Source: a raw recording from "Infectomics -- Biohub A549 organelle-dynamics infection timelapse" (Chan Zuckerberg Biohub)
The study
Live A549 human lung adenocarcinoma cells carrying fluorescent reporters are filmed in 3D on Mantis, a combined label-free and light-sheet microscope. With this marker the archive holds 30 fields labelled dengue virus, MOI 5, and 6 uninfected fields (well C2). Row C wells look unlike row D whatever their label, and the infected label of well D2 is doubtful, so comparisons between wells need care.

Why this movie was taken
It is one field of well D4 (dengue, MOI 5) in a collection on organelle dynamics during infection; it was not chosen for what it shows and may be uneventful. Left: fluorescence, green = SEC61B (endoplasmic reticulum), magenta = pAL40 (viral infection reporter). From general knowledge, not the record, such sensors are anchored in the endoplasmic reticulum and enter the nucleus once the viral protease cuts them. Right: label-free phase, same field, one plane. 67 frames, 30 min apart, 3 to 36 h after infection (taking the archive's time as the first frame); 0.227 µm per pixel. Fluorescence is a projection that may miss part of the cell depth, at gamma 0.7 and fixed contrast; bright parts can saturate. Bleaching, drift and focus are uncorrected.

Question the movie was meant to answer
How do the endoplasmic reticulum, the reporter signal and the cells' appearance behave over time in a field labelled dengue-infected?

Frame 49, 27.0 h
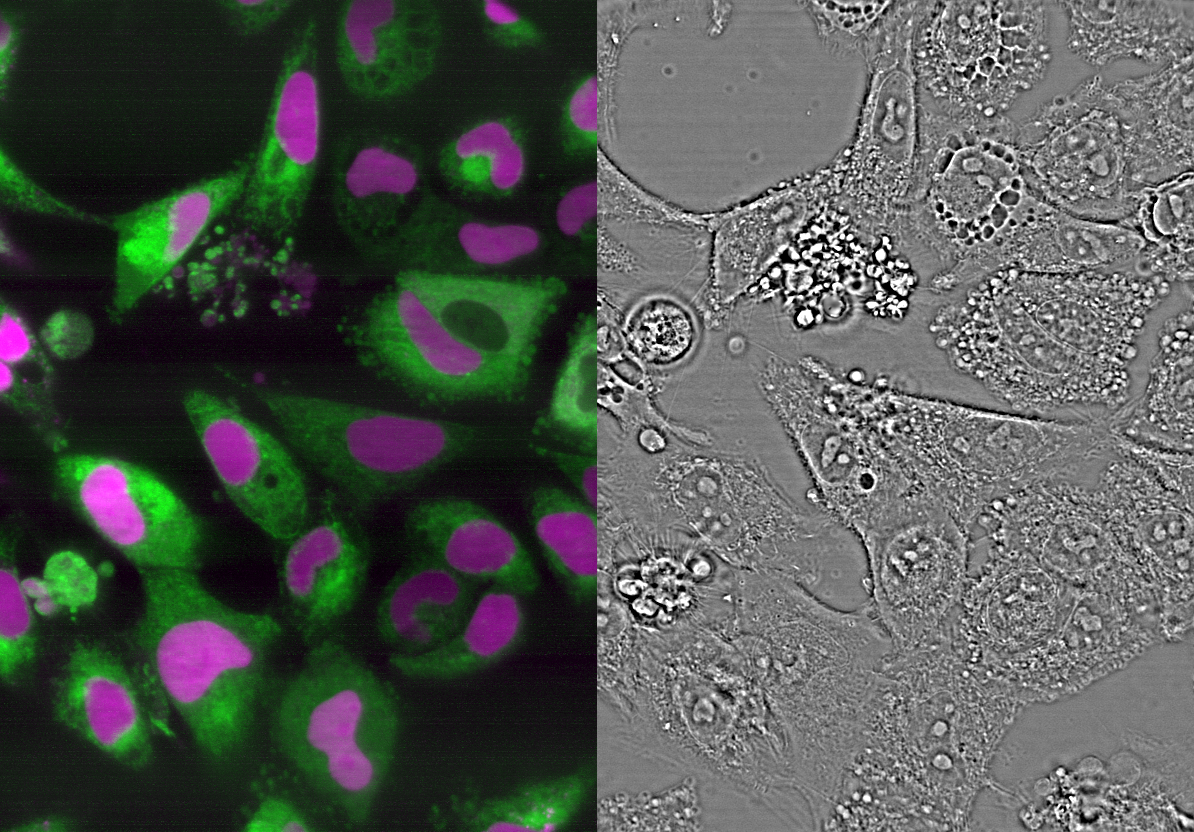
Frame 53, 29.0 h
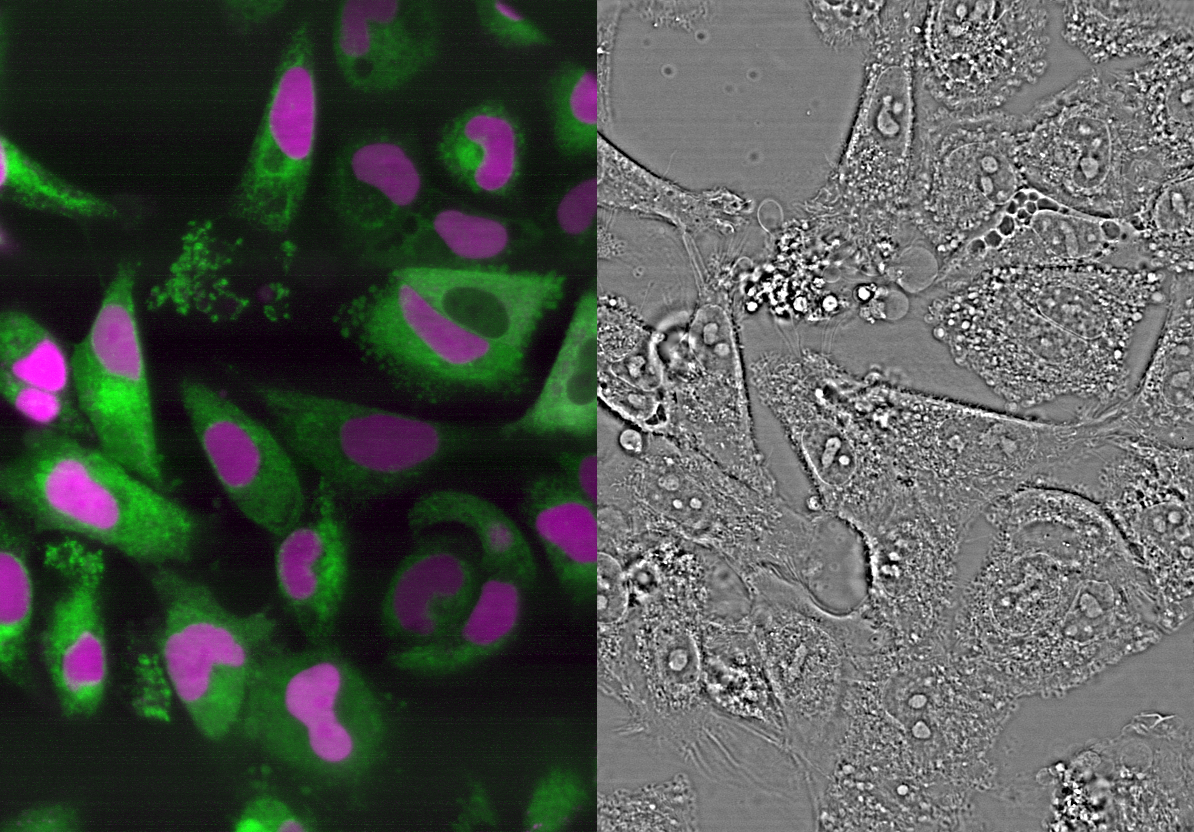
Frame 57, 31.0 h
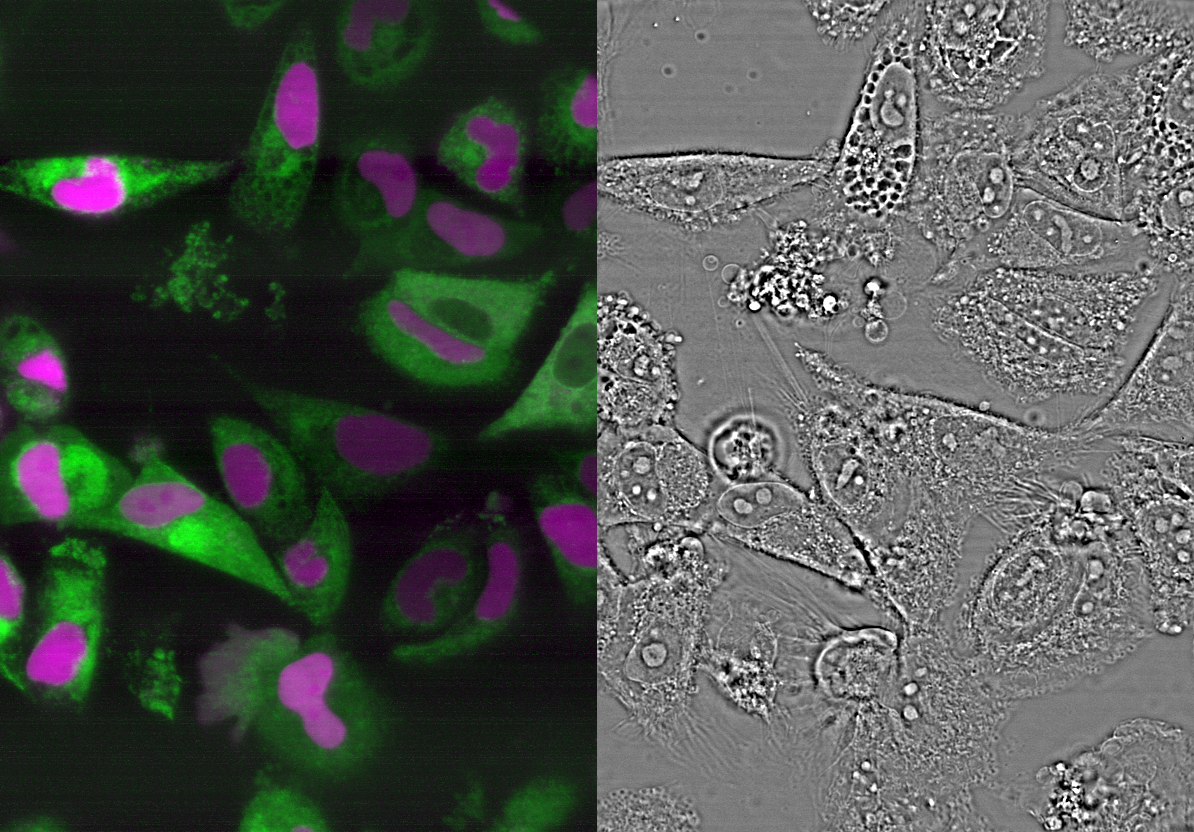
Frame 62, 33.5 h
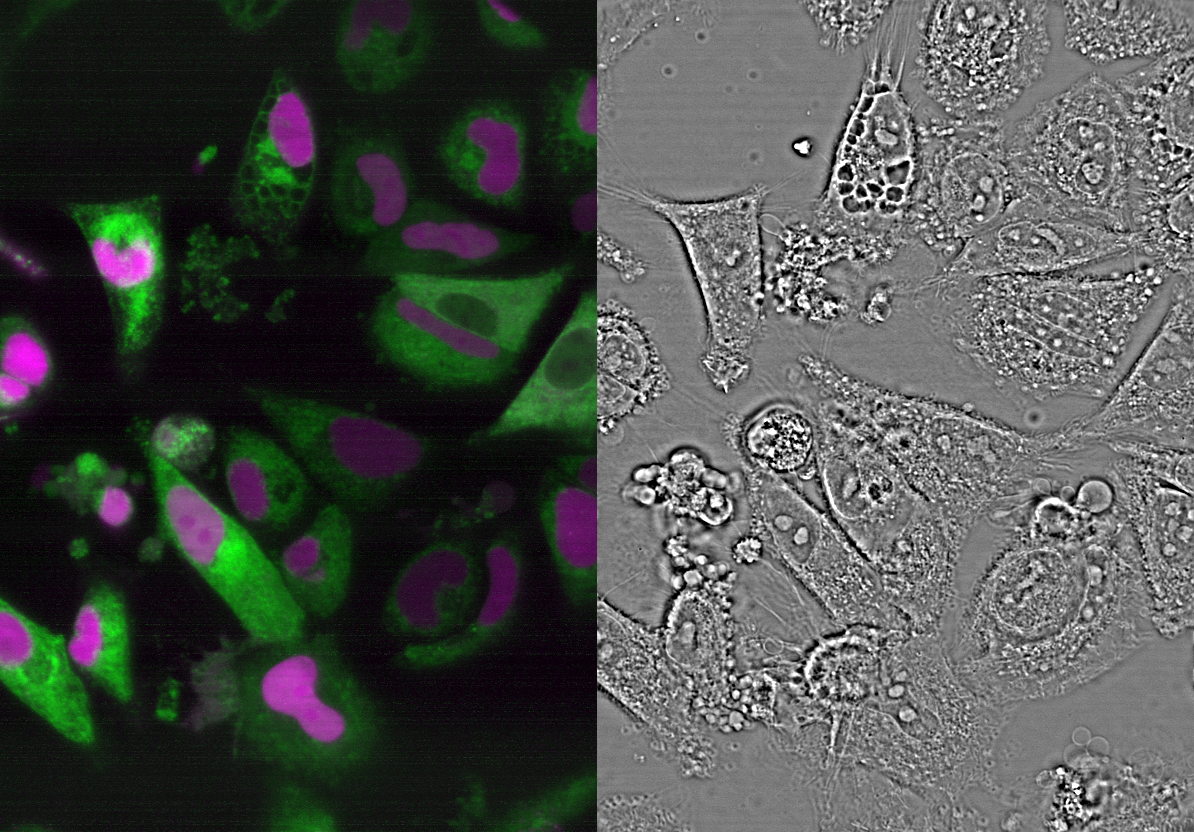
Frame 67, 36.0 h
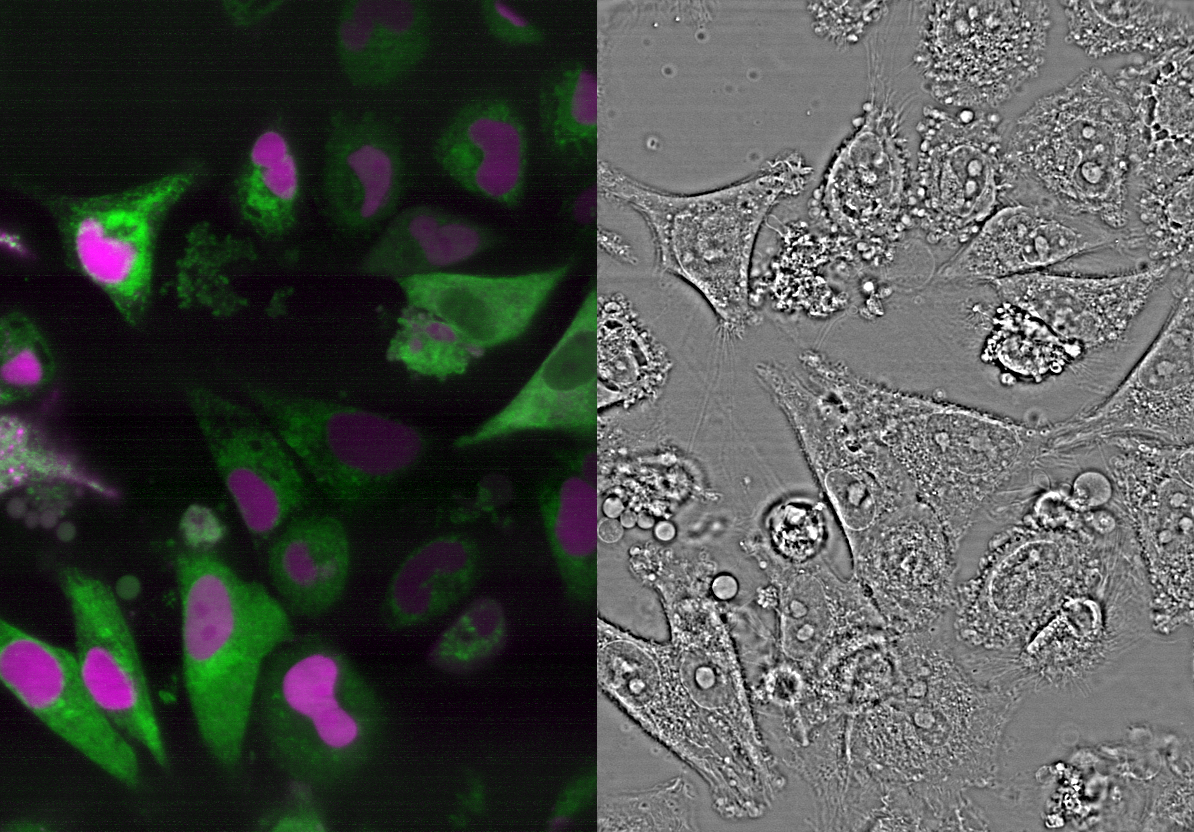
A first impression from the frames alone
An interphase nucleus loses about half its reporter to the cytoplasm, then refills without dividing. Seen: at 34 h the bilobed nucleus is full of reporter. At 35–35.5 h it falls to a little over half its signal while cytoplasmic reporter more than doubles. By 36 h the nucleus is bright and bilobed again, with no rounding and no daughters. Known: dispersal with return is normal in mitosis, and transient envelope rupture with repair occurs in strained nuclei. Inference: this is rupture and repair, or temporary loss of pore function, late in infection. The opposite movements in nucleus and cytoplasm argue against focus alone. If common, nuclear reporter would also measure envelope integrity, not only protease cutting.

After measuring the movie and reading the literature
Some nuclei leak their reporter, then refill
In four non-dividing cells from two dengue-labelled wells, one of them cut by the image edge, a red marker spread from the nucleus into the cell for roughly half an hour to under two hours and then returned to the nucleus; neither the cause nor any link to infection could be tested.

What could not be tested comes first: whether infection is needed, and what fails. The opened movies from other conditions hold too few strongly reporter-filled nuclei to serve as negatives, frames are 30 min apart, and there is one nuclear cargo and no 3D stack.

A cut dengue protease reporter is expected to stay in the nucleus. The first reader saw one nucleus lose it and refill, and the pixels confirm this. In the bilobed cell the linearised nuclear signal goes 52.8, 35.6, 34.4, 51.1 over frames 64-67 while the cytoplasm goes 1.7, 7.1, 5.8, 1.7. Neighbouring nuclei and focus metrics are steady and nothing suggests spliced frames. The projected nucleus shrinks about 43% and returns. Nucleoli persist, so this is not mitosis. Coarse ER puncta appear one frame before the leak, and the cell retracts at frame 66 and respreads.

A detector that also finds mitoses gave 21 hits, of which 4 are accepted as non-mitotic leak and return. A crescent-nucleus cell in the same field reaches an N/C ratio of 3.3 at frame 58 and 17 at frame 59 with unchanged area and no retraction. A dark band crosses it then, but shadow cannot raise its cytoplasm. An edge cell at frames 64-65 is only partly in view and was already fading. A D3 cell at frames 63-64 regains nuclear brightness but in a smaller nucleus, and a vacuole hides the nucleus at the deepest point. So two cases are clear and two are weaker. Puncta before the leak, retraction and nuclear shrinkage are not common to all.

The projection could distort amounts: the first cell's total falls by nearly half and returns, but so does a mitotic cell's. Opposite movement in nucleus and cytoplasm makes depth alone unlikely, not impossible.

The best reading is a reversible failure to keep a soluble protein in the interphase nucleus. Rupture with resealing and a temporary failure of import or pore selectivity are about equally likely. Three cells lose signal over two frames and refill within one, which leans towards sustained failure; the first cell falls within one frame, which does not. A neighbour looks similarly dim and shrunken, then dies, so recovery from a path towards death is possible, by inference.

Transient interphase rupture is known. Dengue protease is linked to nucleoporin loss in infected cells. The nearest opened paper, a dengue live reporter, describes only entry in the passages read. In a limited search I found no leak and return in flavivirus-infected cells. What is left as new is four such events, of a known kind.

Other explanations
1. Projection, depth or excerpt: about 8% for E1, about 5% for E2. The projection may omit depth and does not conserve signal; E1's lobes look smaller while the cell contracts. Against: cytoplasm rises fourfold as the nucleus falls, neighbours and focus are stable, and E2 keeps its area. Not excludable without the stacks.
2. Light-sheet band or shadow: relevant to E2 only, about 3%; it cannot raise cytoplasmic signal.
3. Mitosis or slippage: about 3% for E1 and E2 (nucleoli persist); about 10% for E4, where the nucleus is hidden at frame 64, though one nucleus and no daughters follow.
4. Overlap by another cell: about 3% for E1; same bilobed shape and nucleoli throughout.
5. Aborted death as the context: about 30% for E1, compatible with (a) or (b). For: the neighbour at (200,655) dims and shrinks over frames 51-54 (42 to 31; area 5318 to 3776; frame 50 was 51.0, 5587), fills its cytoplasm, loses its nucleus and dies. Against: E2 shows no retraction.
6. Imaging damage: untested, no unlit control.

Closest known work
Nearest opened: PMC9640912 (passages): FlavER, an ER-anchored NLS reporter with ER marker in DENV-infected U2OS, 20 min frames for 20 h. Same type of reporter; the passages read describe only entry and increase in the nucleus. Left as new: loss and return of the nuclear reporter, in 4 cells, later (31-36 h) than that study filmed.
PMC7600424 (passages): enterovirus version; reporter eventually dispersed by lysis, incomplete entry consistent with restricted transport. Differs: terminal, not reversible.
PMC7354628 (passages): DENV/ZIKV protease linked to nucleoporin loss, and envelope damage by EM in Huh7. A possible cause; no live leak-and-refill in the passages read.
PMC13761373 (one methods passage; abstract): NLS-GFP every 5 min for 36 h; nuclear blebs lead to multiple ruptures. Same kind of readout; no viral infection in what was read.
Abstract only: PMC8657813 (transient interphase rupture and ESCRT repair), PMC10933478 (rupture screen and re-compartmentalisation), PMC8657697 (adenovirus destabilises the nuclear envelope).

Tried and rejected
Splice, drift, focus and saturation checks: clean. Projected total as evidence against redistribution: rejected, since a mitosis shows the same dip. All 8 main hits were looked at: 3 accepted; frames 13, 29, 31 and 41 are a track swap, mitosis or crowding, frame 32 is the mitosis of a check. Of 11 D3 hits, 7 were montaged: 1 accepted, frames 21, 26, 29, 31 and 42 divisions, frame 60 a weak dip (11.4 to 8.1 to 9.9) in a vacuolated cell, not counted but not excluded. Four D3 hits (frames 48, 23, 23, 50) and both C2 hits, small, edge or weak, were not viewed. Infected against uninfected: not testable. Nucleus-hours before and after 31 h were not compared, so late timing is a description only.

